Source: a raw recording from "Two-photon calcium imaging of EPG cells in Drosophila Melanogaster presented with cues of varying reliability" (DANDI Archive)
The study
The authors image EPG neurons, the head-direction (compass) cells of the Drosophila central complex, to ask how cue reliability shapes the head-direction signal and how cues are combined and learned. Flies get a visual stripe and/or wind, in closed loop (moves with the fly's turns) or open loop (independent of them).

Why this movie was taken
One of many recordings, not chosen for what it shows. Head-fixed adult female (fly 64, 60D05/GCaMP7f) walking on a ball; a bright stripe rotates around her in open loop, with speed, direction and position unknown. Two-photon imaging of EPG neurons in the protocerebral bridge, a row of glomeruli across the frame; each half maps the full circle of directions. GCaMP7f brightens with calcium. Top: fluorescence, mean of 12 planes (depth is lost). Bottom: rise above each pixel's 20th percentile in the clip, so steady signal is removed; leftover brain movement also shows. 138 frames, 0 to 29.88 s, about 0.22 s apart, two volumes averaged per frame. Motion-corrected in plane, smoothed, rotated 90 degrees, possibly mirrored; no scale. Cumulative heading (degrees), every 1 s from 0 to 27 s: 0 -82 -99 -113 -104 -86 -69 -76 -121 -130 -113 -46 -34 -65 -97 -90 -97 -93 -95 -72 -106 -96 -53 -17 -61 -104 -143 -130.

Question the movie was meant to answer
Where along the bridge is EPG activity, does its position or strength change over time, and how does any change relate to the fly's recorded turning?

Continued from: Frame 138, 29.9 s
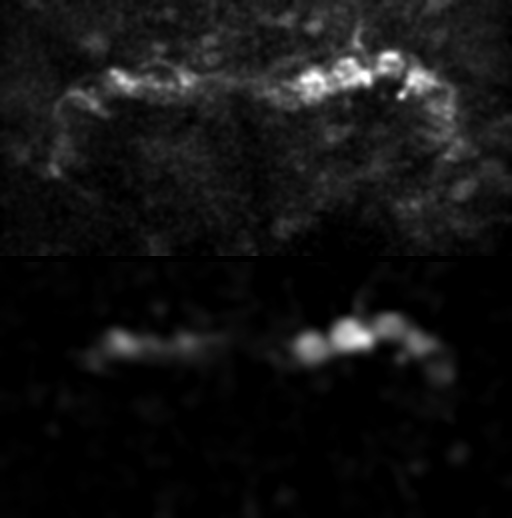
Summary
EPG neurons encode heading as a bump of activity, held compact in known models by local excitation and broad inhibition and moved by self-motion and visual input. GCaMP7f showed this bump as matched activity in the two bridge halves, which shifted in register. It cycled every 5.7 s between two regions. It was mid-map at 0–1, 4.1–6.5, 10–12.4, 15.9–18.1, 21.4–24.2 s and from 26.8 s to the end. It was at the wrap-around, where the ends of each half represent neighbouring directions, near 2.6–3.5, 7.9–9.4, 13.5–15.3, 19–20.5 and 25–26.2 s. Return to mid-map usually ran laterally, from the brighter half's first and second glomeruli to the third, then fourth and fifth. The way back varied: a medial slide (6.5–7.9 s), wavering then medial (17.5–19 s), a spread to both flanks (1.5–2, 12.9 s), or passage through the outer glomeruli and over the join (24.4–25.7 s). Averaged over cycles, the glomeruli peak in the order of one-way lateral travel, although the outer ones are usually weak. The leading glomerulus usually dimmed during handovers as activity spread, then the bump sharpened.

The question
The movie answers this partly. It clearly shows where activity lies and that it moves: compare 10.0 s (third glomerulus leading), 15.5 s (spreading from the wrap-around) and 24.4 s (fifth and sixth). Strength falls in handovers and is similar on each mid-map visit in the brighter half, whose brightest glomeruli reach the display limit. Turning is related to the bump but does not account for it. Heading swung with the same period of about 5.7 s, low near 3, 9, 14, 20 and 26 s and high near 6, 12, 19 and 23 s, and correlated moderately with bump position (0.6). However, its swings (about 60 degrees on average) were smaller than the bump's travel, and large shifts occurred with little turning (3.7–4.1, 15.3–16.4 s) or turning of opposite sign (18.5–19, 24.4–25.1 s). This favours the stripe as main driver, with the fly perhaps also turning in response to it; it is unproven without the stripe's position. In another open-loop recording from this fly, the bump kept cycling, about every 2 s, while her heading was almost still, so turning is not needed. Heading after 27 s is missing.

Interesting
1. The bump dwells in two regions, and the outer glomeruli lead clearly only around 24.4–25.1 s. Visual input may map unevenly onto the ring, or the stripe may pause, jump or leave view. Dwelling: fairly sure; cause: unsure. Test by aligning bump phase with the stripe record and repeating at other speeds and directions.

2. Turning and bump share one rhythm. The fly may steer with the stripe, so self-motion and vision would be correlated even in open loop, and matches such as 10–11.3 or 22–23.6 s cannot be credited to self-motion. Shared period: fairly sure; cause: unsure, since few cycles were seen. The small medial retreats after each lateral peak, including 17.6 s with almost no turning, may belong to this rhythm too. Test by regressing bump velocity on fast-sampled turning and stripe velocity, comparing still and walking periods, then silencing the P-EN neurons that in other work carry turning signals.

3. The bump's peak falls to roughly half or less in several transitions (1.7, 3.9, 7.4, 13.1 s) while activity broadens. This could mark cue conflict, or fast movement smeared by averaging and GCaMP decay. Fast turns (11.3, 22.9 s) did not clearly strengthen the brighter half beyond the visit with almost no turning (17.2 s), but display clipping limits that test. Moderately sure of the broadening, unsure of the cause. Test with faster imaging, measured bump width and amplitude, and darkness trials.

